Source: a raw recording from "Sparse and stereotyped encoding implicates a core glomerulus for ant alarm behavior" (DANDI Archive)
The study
The authors image odour-evoked calcium signals in the antennal lobe, the brain's first smell centre, of living clonal raider ants (Ooceraea biroi). They ask how alarm pheromones are represented across its glomeruli, and how alike this is between individuals.

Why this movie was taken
It is one of many recordings, with alarm pheromones, general odorants or paraffin oil (negative control); this ant belongs to the unilateral alarm pheromone set. The worker (clonal line B, 97-104 days into adulthood) expresses GCaMP6s in olfactory sensory neurons (ObirOrco-QF2, 15xQUAS-GCaMP6s; also ie1-DsRed); their axons brighten as calcium rises. 48% 6-methyl-5-hepten-2-one is given from 2.3 to 7.3 s. Right antennal lobe, two-photon; up is lateral, right anterior, though the picture may be rotated or mirrored. Left: fluorescence, dim planes brightened. Right: largest dF/F among planes against the first two volumes, black 0% or less to white +155%; falls are not shown. Maximum projection of 8 of 33 planes, 15 µm apart (35-140 µm deep), so depth is lost. 40 volumes, about 1.2 s apart, 0-47.18 s; 0.385 µm per pixel. Sideways shifts are corrected, but not depth drift or bleaching; movement can cause speckle, patches or bright edges at right.

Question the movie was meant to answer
Does fluorescence in the antennal lobe change around the pheromone presentation, and if so where, when and for how long?

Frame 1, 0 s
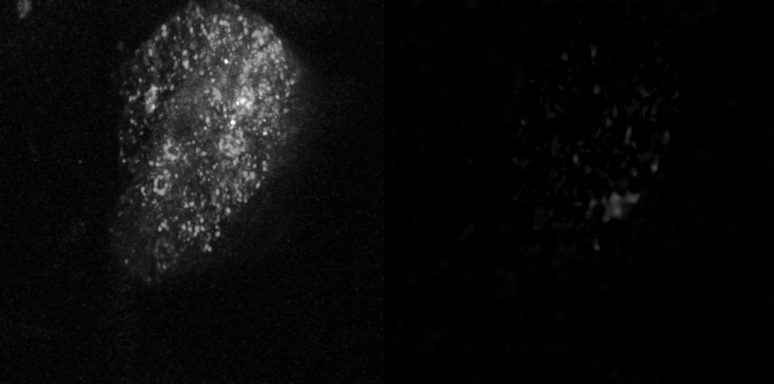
This is the right antennal lobe of a living clonal raider ant, where olfactory sensory neurons deliver odour information from the antenna. Each of these neurons typically expresses one odorant receptor together with the co-receptor Orco. Axons sharing a receptor usually converge on one glomerulus, where they synapse onto projection neurons and local interneurons; ants have several hundred glomeruli. When an odorant opens the receptor-Orco channels, spikes reach the axon terminals and calcium enters, which GCaMP6s reports as brightening. Because only the sensory neurons carry the sensor, the movie reads the lobe's input rather than its output. The alarm pheromone 6-methyl-5-hepten-2-one, due at 2.3 s, will test whether it recruits few glomeruli or many.

The lobe is now in its pre-odour state. Resting fluorescence fills an elongated neuropil dotted with bright puncta, probably axon swellings or granular material, some ringed around what may be single glomeruli. Most of the lobe shows almost no dF/F, but a weak patch glows at the medial, anterior-facing margin. Since the baseline averages the first two volumes, those axons must be brighter now than in the next volume. That suggests spontaneous activity subsiding, or a small movement; it cannot be a response to the pheromone.

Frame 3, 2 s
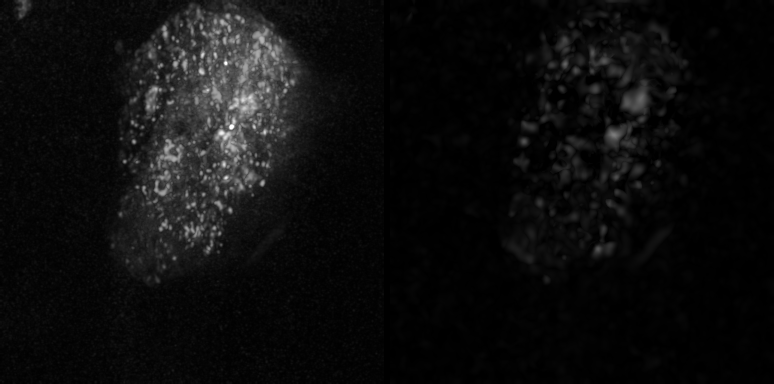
The lobe is at the moment the pheromone is due, and its sensory axons do not yet show a clear odour response. Two compact patches in the central to anterior lobe have brightened modestly, and their size would suit single glomeruli whose axon terminals are taking up calcium. Both were already faintly raised in the previous volume, before odour onset, so spontaneous firing or tissue movement may explain at least part of their rise. This volume falls around valve opening, so an early response cannot be excluded.

The weak speckle across the lobe is more likely movement: the puncta have rearranged, and a thin strand just outside the medial-anterior edge has come into view, as expected if the brain shifted in depth. The initial medial patch faded within one volume, so it was transient. A real response should strengthen and hold its position over the next volumes.

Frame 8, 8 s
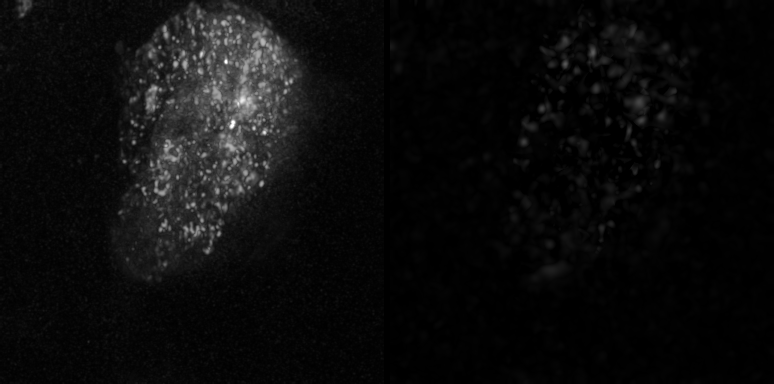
The lobe's sensory axons have passed through the whole scheduled pheromone presentation without a clear, sustained calcium response in the sampled planes. GCaMP6s rises within a few hundred milliseconds and decays over a second or more, so several seconds of strong input should have built up in fixed glomeruli. Instead, both compact patches dimmed by 4 s. The central one flickered back at about half strength at 6 s and was gone again by 7 s, which argues against a growing odour response. The more lateral-anterior one recovered modestly, was strongest near 6 s and is now fading. Weak calcium entry into one glomerulus's terminals remains possible, but it never exceeded its level around odour onset.

Movement in depth is a strong rival explanation: the strand outside the medial-anterior edge strengthened as that patch weakened, dimmed as it recovered, and has now almost gone. Responding glomeruli could also lie between the displayed planes, or the odour could have arrived late, so this is not proof of silence.

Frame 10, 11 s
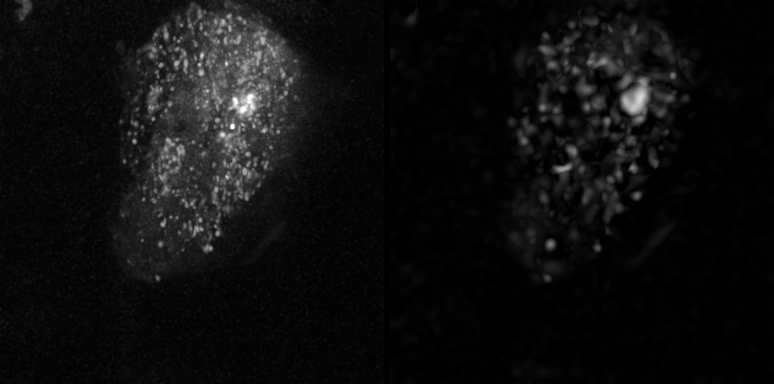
A strong calcium rise has begun in sensory axon terminals of probably one glomerulus, in the lateral-anterior lobe where the weak patch sat. The patch brightens clearly by 10 s and further by 11 s, holding its place and growing to about 10 µm wide and 14 µm long, a plausible glomerular size. At 10 s the speckle elsewhere had barely changed and the outside strand was absent, so movement alone poorly explains the onset. A fainter, diffuse rise lateral to it may mark neighbouring terminals, but is less distinct by 11 s.

By 11 s the brain has probably also shifted: speckle spreads lobe-wide and the strand faintly returns, so the latest amplitude is uncertain and the small spots elsewhere are not good evidence of recruitment.

The steep rise starts one to two seconds after scheduled odour offset. In steadier recordings from another raider-ant preparation given this odour on the same schedule, a single glomerulus likewise starts to rise only at about 7-10 s. The lag therefore probably reflects late arrival or slow build-up of odorant, although spontaneous firing in this trial is not excluded. So far, the input looks sparse.

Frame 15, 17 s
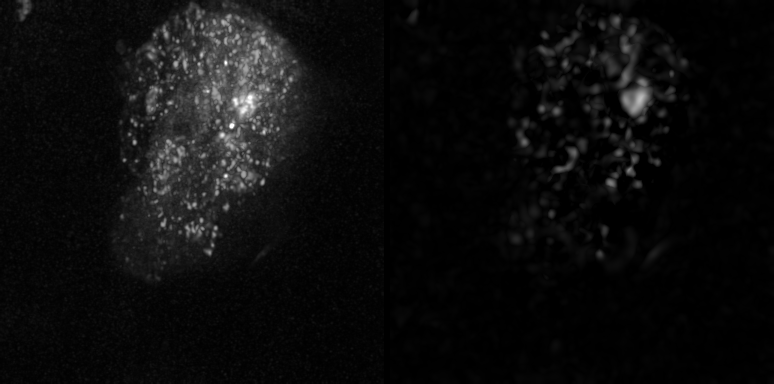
The sensory axon terminals in the lateral-anterior glomerulus hold their calcium high, so the response is a plateau rather than a brief burst. The patch stays bright and keeps its place and size from 11 to 15 s, then dims modestly by 16-17 s, perhaps the start of recovery. Having lasted about 7 s, it outlives what GCaMP6s decay after a short burst would usually produce. The neurons probably kept firing, perhaps because odorant lingers near the antenna or on its receptors. Persistent firing without odour is also possible.

Movement does not readily explain the plateau: the strand outside the lobe and the speckle wax and wane between volumes, while this patch persists. By contrast, a curved central spot and a streak running laterally from the patch come and go, so they are probably shifted structures rather than recruited glomeruli. A compact patch just medial and posterior to the responder, at the site of the central patch seen at 2 s, also flickers: it glows at 12 and 16 s and is gone at 17 s. It could be brief input to a second glomerulus, but it rises in volumes when the strand is prominent. Convincing input is still confined to probably one glomerulus in the displayed planes, although depth shifts make the small decline uncertain.

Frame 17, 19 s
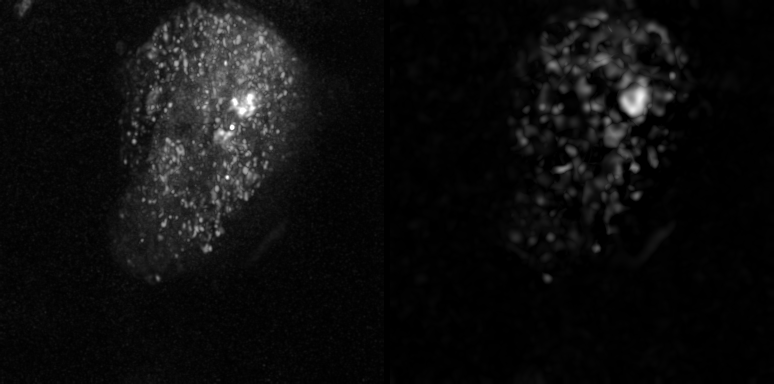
The sensory axon terminals in the lateral-anterior glomerulus still carry high calcium about 12 s after the pheromone was due to end. The patch dims by a further fifth from 17 to 18 s, then brightens strongly at 19 s without moving. The dimming I read as a possible start of recovery therefore looks more like a change in depth, or a pause in firing.

The rebound itself is not clean evidence of renewed firing, because dF/F rises across the lobe in the same volume and puncta rearrange, as expected if the brain moved. The patch has a brighter rim, which could show terminals concentrated in the glomerular cortex, as in honeybees. Misalignment with the baseline is unlikely to be the whole cause, because resting-plus-evoked fluorescence itself shows a cup of bright lobes around a dim centre, open on the lateral side, since 11 s.

The compact patch just medial and posterior to it returns, where fluorescence has also brightened. It was there at 2, 12 and 16 s and absent at 17-18 s, so it marks a fixed site that flickers: a second glomerulus receiving intermittent input, or one that depth shifts bring into view. The streak lateral to the main patch has largely gone, supporting its reading as a shifted structure.

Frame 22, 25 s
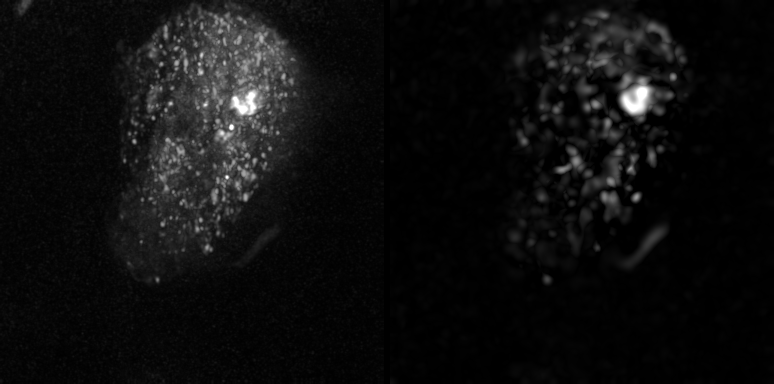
The sensory axon terminals in the lateral-anterior glomerulus still hold high calcium about 18 s after scheduled odour offset, with no sustained decline. Their patch stays in place from 19 to 23 s, dims at 24 s, then reaches its brightest at 25 s. Such a dip and jump between volumes probably includes depth movement: the strand outside the lobe almost vanishes at 24 s and returns at 25 s. The peak is therefore weak evidence for stronger firing, but the persistence of the patch supports prolonged input, from lingering odorant or self-sustained activity. The dimmer centre recurs, which fits terminals concentrated in the glomerular rim, though it does not prove it.

The compact patch medial and posterior to it lasts until 24 s, so weak input to a second glomerulus remains possible. However, it largely disappears at 25 s, as the curved central spot also weakens. Their shared change points to movement, leaving only one convincing responder in the displayed planes.

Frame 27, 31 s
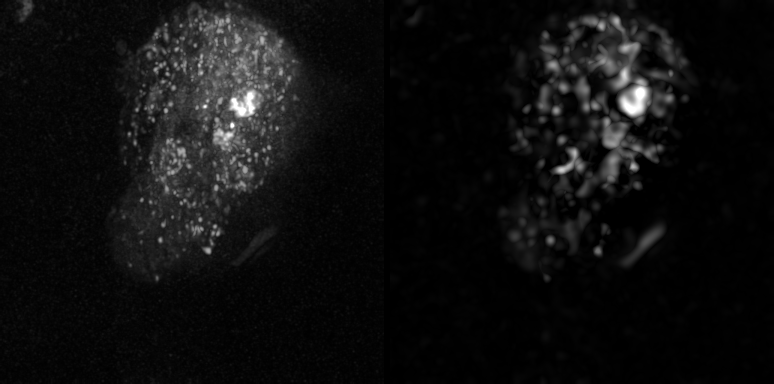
The sensory axon terminals in the lateral-anterior glomerulus still hold high calcium about 24 s after scheduled odour offset, with no decay across these volumes. Their patch keeps its place and size, dims slightly at 29 s and is bright again by 31 s, a fluctuation no larger than earlier movement-linked ones. Receptor neurons often adapt to steady odour, so input held this long suggests lingering odorant, weak adaptation or self-sustained firing. The dimmer centre persists through several shifts, modestly strengthening the case for a real rim of terminals.

The compact medial-posterior patch is faint from 27 to 30 s, then returns clearly at 31 s, when raw fluorescence there also rises. It does not simply follow the curved central spot, which is strong at 28 s when the patch is weak, so my shared-movement argument was too strong. Intermittent input to a second glomerulus remains possible, but the lateral streak and general speckle also strengthen at 31 s, so a depth shift could reveal it too.

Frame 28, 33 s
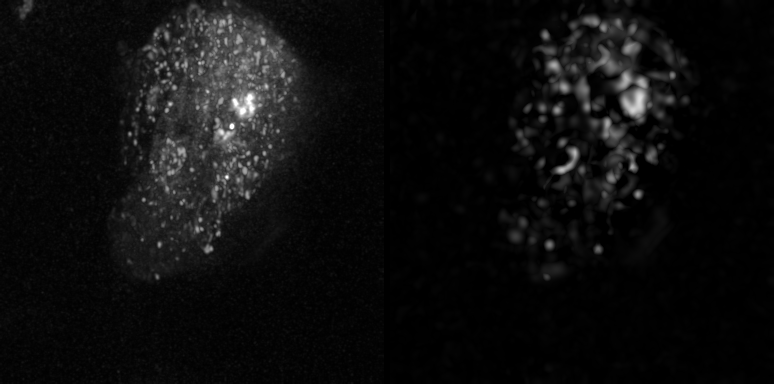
The sensory axon terminals in the lateral-anterior glomerulus still hold raised calcium about 25 s after scheduled odour offset, but their signal has dropped clearly within about one volume. The patch keeps its place and its dimmer centre. GCaMP6s could fall this fast if firing weakened, so offset may be starting. However, the strand outside the medial-anterior edge has almost vanished in the same volume, just as it did during the 24 s dip, which reversed at the next volume. A depth shift is therefore the likelier main cause, and only a decline that continues would show that the input is ending.

The medial-posterior patch also fades and loses its compact outline, while the curved central spot stays bright. The patch's 31 s return was thus brief and coincided with the strand's visibility, which weakens the case for a second responding glomerulus without excluding intermittent input.

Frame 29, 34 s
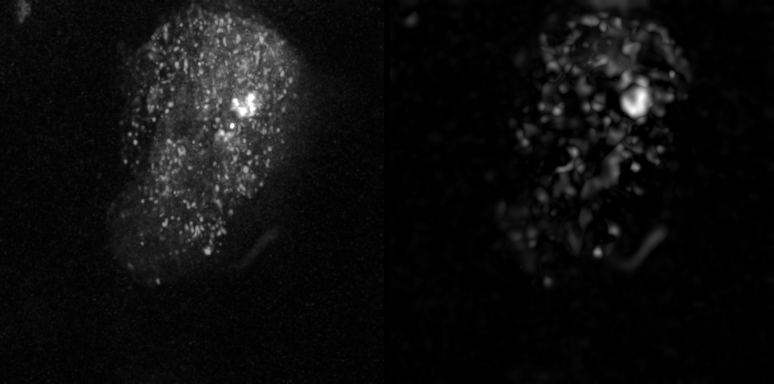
The sensory axon terminals in the lateral-anterior glomerulus still hold high calcium about 27 s after scheduled odour offset, so the drop at 33 s was not the start of recovery. Their patch regains most of its brightness in one volume, in the same place and with the same outline. The strand outside the medial-anterior edge reappears with it, while a ring of puncta in the central lobe breaks up, so the brain has probably moved in depth again. That repeats the dip and rebound of 24-25 s and makes a brief pause in firing less likely, though still possible.

The dimmer zone persists but sits off-centre, so terminals may fill the glomerulus unevenly rather than form a complete rim.

The medial-posterior patch stays faint although the strand is back, so depth alone does not explain its visits; a second input remains unproven. A dim, broad band in the central lobe, medial to the responder, returns after breaking up at 33 s. It was brighter at 27-28 and 31 s and comes and goes with the strand, so it is probably shifted tissue.

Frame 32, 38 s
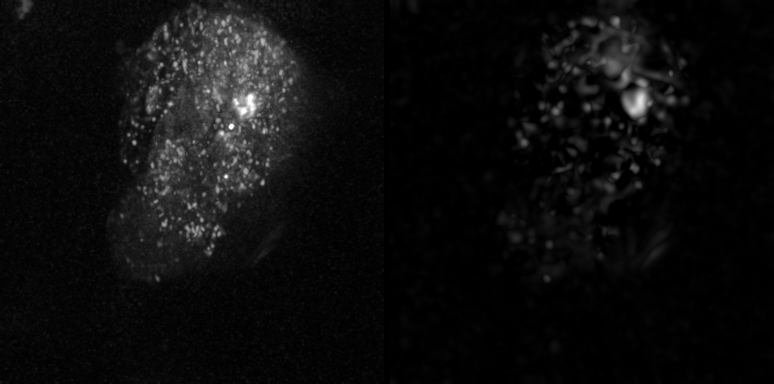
The sensory axon terminals in the lateral-anterior glomerulus still hold high calcium about 31 s after scheduled odour offset. Their patch stays in place, bright through 35 s and modestly dimmer at 36-38 s. Its outline narrows medially over the same volumes and the strand outside the lobe fades, so a depth shift could explain the decline as readily as weakening input. Bleaching is a poor explanation, since resting fluorescence across the rest of the lobe holds steady over these volumes. By 38 s the speckle has dropped across most of the lobe while the patch remains by far the strongest signal, which again separates its calcium rise from movement.

The broad central band brightens at 35 s, breaks up at 36 s and is almost gone by 38 s, along with the curved central spot, supporting its reading as shifted tissue.

A diffuse glow lateral to the responder, already present at 34 s, stands out more at 38 s as the surroundings dim. It could be weak input to neighbouring terminals, but the streak beside it also returns, so displaced tissue is at least as likely.

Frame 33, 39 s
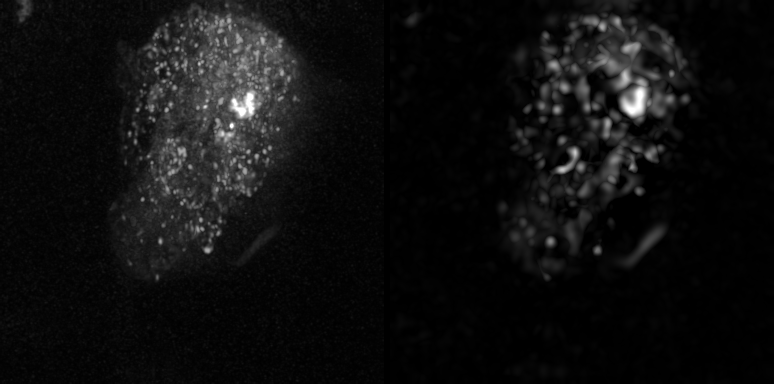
The sensory axon terminals in the lateral-anterior glomerulus still hold high calcium about 32 s after scheduled odour offset, so the modest dimming at 36-38 s was not a lasting decline. Their patch returns to near-maximal brightness in one volume, in the same place, and its medial end broadens again. The strand outside the medial-anterior edge, the curved central spot, parts of the broad central band and lobe-wide speckle return with it. This is the third such joint rebound, so depth movement is the likeliest cause, and bleaching cannot explain a fall that reverses.

The dimmer zone keeps its lateral-posterior position within the patch through this shift, supporting uneven filling by terminals over a complete rim.

The diffuse glow lateral to the responder breaks into streaks and small pieces rather than holding one outline, which favours displaced tissue over input to neighbouring terminals. Convincing input remains limited to one probable glomerulus in the displayed planes.

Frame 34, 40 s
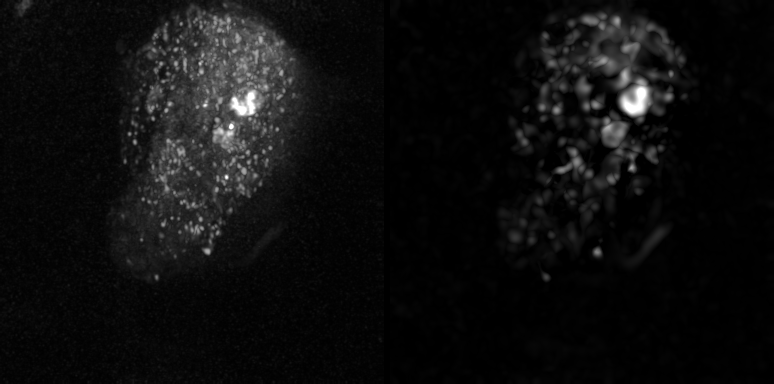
The sensory axon terminals of a probable second glomerulus, medial and posterior to the main responder, have probably taken up more calcium within about one volume. A compact, rounded patch, about 9 µm across and so somewhat narrower than the main one, fills in where only a dim, broken signal was raised at 39 s, and raw fluorescence brightens there too. This is the spot seen at 2, 12, 16, 19-24 and 31 s. This time the strand outside the lobe dims, the curved central spot breaks up and the broad band fades, so the patch is not part of another joint rebound. That strengthens the case for intermittent input, and I leaned too far towards a single responder. However, its raw fluorescence is no higher than in those earlier visits, including the one at odour onset, so it is not a growing odour response, and a depth shift exposing a brighter plane remains possible.

The lateral-anterior glomerulus still holds high calcium about 33 s after scheduled odour offset, now slightly brighter and broader, with its dimmer zone kept. If both signals are neural, one receptor population fires steadily while its neighbour fires in bouts, perhaps spontaneously.

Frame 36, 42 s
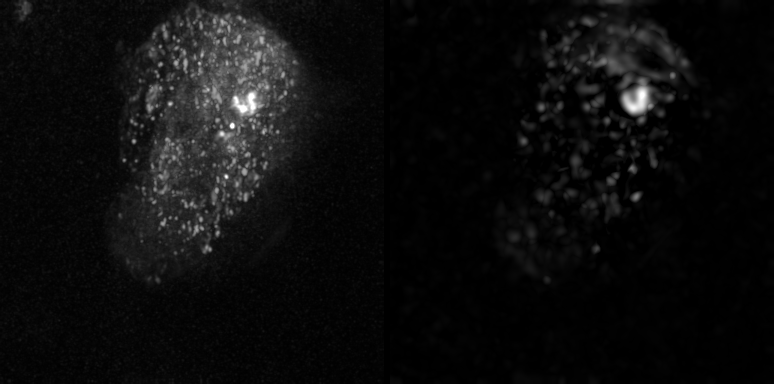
The axon terminals of the probable second glomerulus, medial and posterior to the main responder, lose their raised signal within about two volumes. Their patch dims clearly at 41 s but keeps part of its outline, then is gone by 42 s, and raw fluorescence there falls too. A stepwise fade suits GCaMP6s decaying after a short bout of firing. At 41 s most neighbouring spots hold their pattern, which favours real calcium decay, but the strand outside the lobe nearly vanishes in the same volume, so a depth shift may contribute. By 42 s speckle has rearranged widely, making the final loss ambiguous.

The lateral-anterior glomerulus still holds high calcium about 35 s after scheduled odour offset. Its patch becomes slightly smaller and dimmer by 42 s, no more than in earlier reversible dips, and keeps its dimmer zone. Its input therefore remains sustained, whereas any input to its neighbour is brief. The diffuse glow lateral to it changes shape again, as displaced tissue would.

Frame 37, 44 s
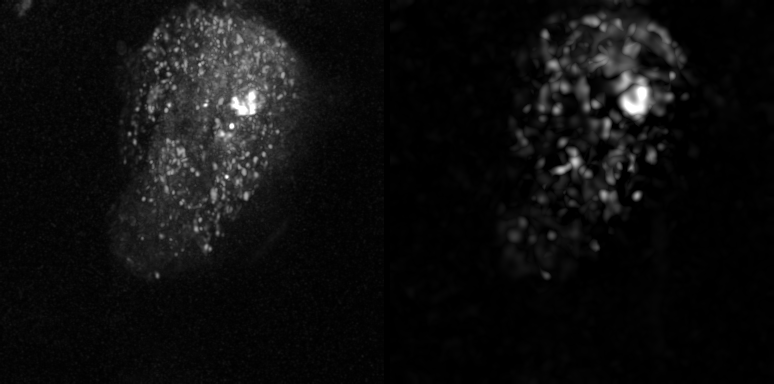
The sensory axon terminals in the lateral-anterior glomerulus still hold high calcium about 36 s after scheduled odour offset, so the slight dimming at 42 s was again not recovery. Their patch brightens and broadens within about one volume without moving. Puncta regroup into a ring in the central lobe, the curved central spot returns and speckle strengthens across the lobe in the same volume, so a depth shift probably explains much of this step. Stronger firing could add to it, but cannot be separated here. The dimmer zone shrinks yet keeps its lateral-posterior position, still consistent with uneven filling by terminals.

A small spot abutting the responder on its lateral-posterior side also brightens. It could be neighbouring terminals, but its rise with the speckle favours displaced tissue.

The probable second glomerulus does not regain its compact, rounded patch; only a narrow streak lies near its place. Its 40 s signal therefore remains brief, whereas the main input shows no sign of ending.

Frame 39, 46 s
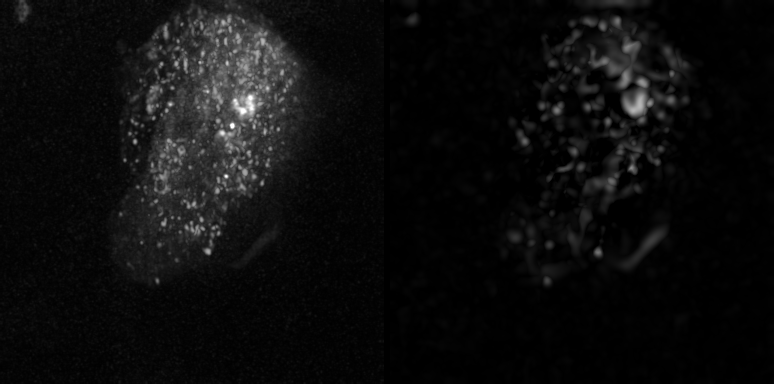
The sensory axon terminals in the lateral-anterior glomerulus still hold raised calcium about 39 s after scheduled odour offset, but their signal falls over two volumes: slightly at 45 s, then steeply by 46 s, when raw fluorescence there also drops. The patch stays in place and keeps its dimmer zone, but narrows as its lateral end separates into a small spot.

Two successive falls could mark weakening firing, with GCaMP6s decaying as calcium is cleared. However, the brain has probably moved in depth: the strand outside the medial-anterior edge becomes clear at 45-46 s, another structure appears beyond the lateral-posterior edge, and puncta rearrange across the lobe. Here the strand strengthens as the responder dims, unlike in the 24 and 33 s dips, so strand visibility alone cannot correct the amplitude. True offset therefore remains uncertain.

The probable second glomerulus shows no new bout, and the faint central bands probably reflect shifted tissue.

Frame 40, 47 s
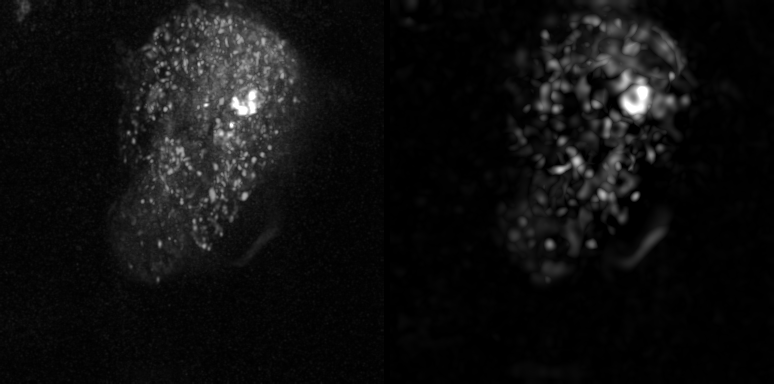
The sensory axon terminals in the lateral-anterior glomerulus still hold high calcium about 40 s after scheduled odour offset, so the fall at 45-46 s was not the end of the input. Their patch returns to near-maximal brightness within one volume, in the same place, and raw fluorescence there rises too. Speckle strengthens across the lobe at the same time, so a depth shift probably explains much of the jump. The strand outside the lobe stays visible, confirming that it cannot be used to correct the amplitude. The dimmer zone is now almost enclosed, so a rim of terminals remains possible.

The probable second glomerulus shows no compact, rounded patch, and the faint glow just anterior to the responder is probably displaced tissue.

The recording thus ends with one convincing input, which began around 10 s and never visibly recovered. This trial alone cannot prove that the pheromone caused it. However, the matching glomerulus in another recording of this ant with the same odour also brightens and stays raised to the end, and no site does so in a paraffin oil recording from another ant. A pheromone response is therefore much likelier than spontaneous firing, while its persistence could still come from lingering odorant or self-sustained activity.

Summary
Olfactory sensory neurons carry odour information from the antenna to the antennal lobe. Neurons sharing a receptor usually converge on one glomerulus, and GCaMP6s reports calcium entering their terminals, the lobe's input. During scheduled 6-methyl-5-hepten-2-one (2.3-7.3 s), two compact patches glowed weakly, but both were already raised beforehand and neither grew steadily. Around 10 s, terminals of probably one of them, a lateral-anterior glomerulus, took up calcium strongly. Their patch, about 10 µm wide and 14 µm long, kept its place and stayed raised until the recording ended at 47 s. Dips near 16-18, 24, 33, 36-38 and 46 s all reversed, and from 11 s the patch's brightness rose and fell with speckle across the rest of the lobe (correlation about 0.7), so movement in depth probably caused much of its fluctuation. The other early patch, medial and posterior to it and a probable second glomerulus, was raised intermittently from odour onset: at 2, 12, 16, 19-24 and 31 s, and most clearly at 40 s, before vanishing by 42 s. Other changes were mostly shifting speckle and displaced structures. Sustained input therefore looked sparse, late and long.

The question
Yes, with limits. Fluorescence changes clearly, but after the scheduled presentation rather than convincingly during it. One lateral-anterior glomerulus rises around 10 s and remains raised for at least 37 s, as the 17, 33, 40 and 47 s frames show against the dark site at 0 s. A second, medial-posterior site flickers and remains uncertain. This trial alone cannot assign the cause, but other recordings favour the pheromone: the same glomerulus brightens and stays raised in a second recording of this ant with this odour, and two recordings from other subjects show a single glomerulus rising at about 7-10 s and lasting. In a paraffin oil recording from another ant, signals only flickered. Late odour arrival or slow build-up is therefore a better explanation of the lag than spontaneous firing. Depth movement obscures amplitudes, and the displayed planes could miss other responders. No final recovery is seen.

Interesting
1. The main glomerulus's calcium outlasts scheduled odour offset by about 40 s. Its receptor neurons might adapt weakly, clear odorant slowly or fire persistently. I am confident of the persistence, which recurs in the other recordings with this odour, but not of its cause. Measuring odorant at the antenna with a photoionisation detector while recording the same neurons there could separate lingering odorant from self-sustained firing.

2. The probable second glomerulus flickers while its neighbour stays high. This could be intermittent firing of a separate receptor population, presynaptic inhibition gating calcium entry, or depth shifts exposing it; it was already bright at odour onset. In this ant's recording with 4-methyl-3-heptanol, the matching site brightens more strongly, also intermittently. As a guess, the pair may be the two "panic glomeruli" described in this species, one broadly tuned and one that responds to the alcohol 4-methyl-3-heptanol but not to 4-methyl-3-heptanone (PMC11265976). Confidence is low. Faster imaging with a calcium-insensitive reference, with all alarm compounds in one ant, would test this.

3. The main patch has a dimmer zone, open laterally, visible in fluorescence from 11 s, lateral-posterior in later volumes and almost enclosed at 47 s. Terminals may fill the glomerulus unevenly or concentrate in its rim; the same cup shape in the ant's second recording argues against an artefact of this baseline. Confidence is high that the zone is real, low for its anatomy. Co-labelling sensory axons and synapses in fixed tissue would show it.

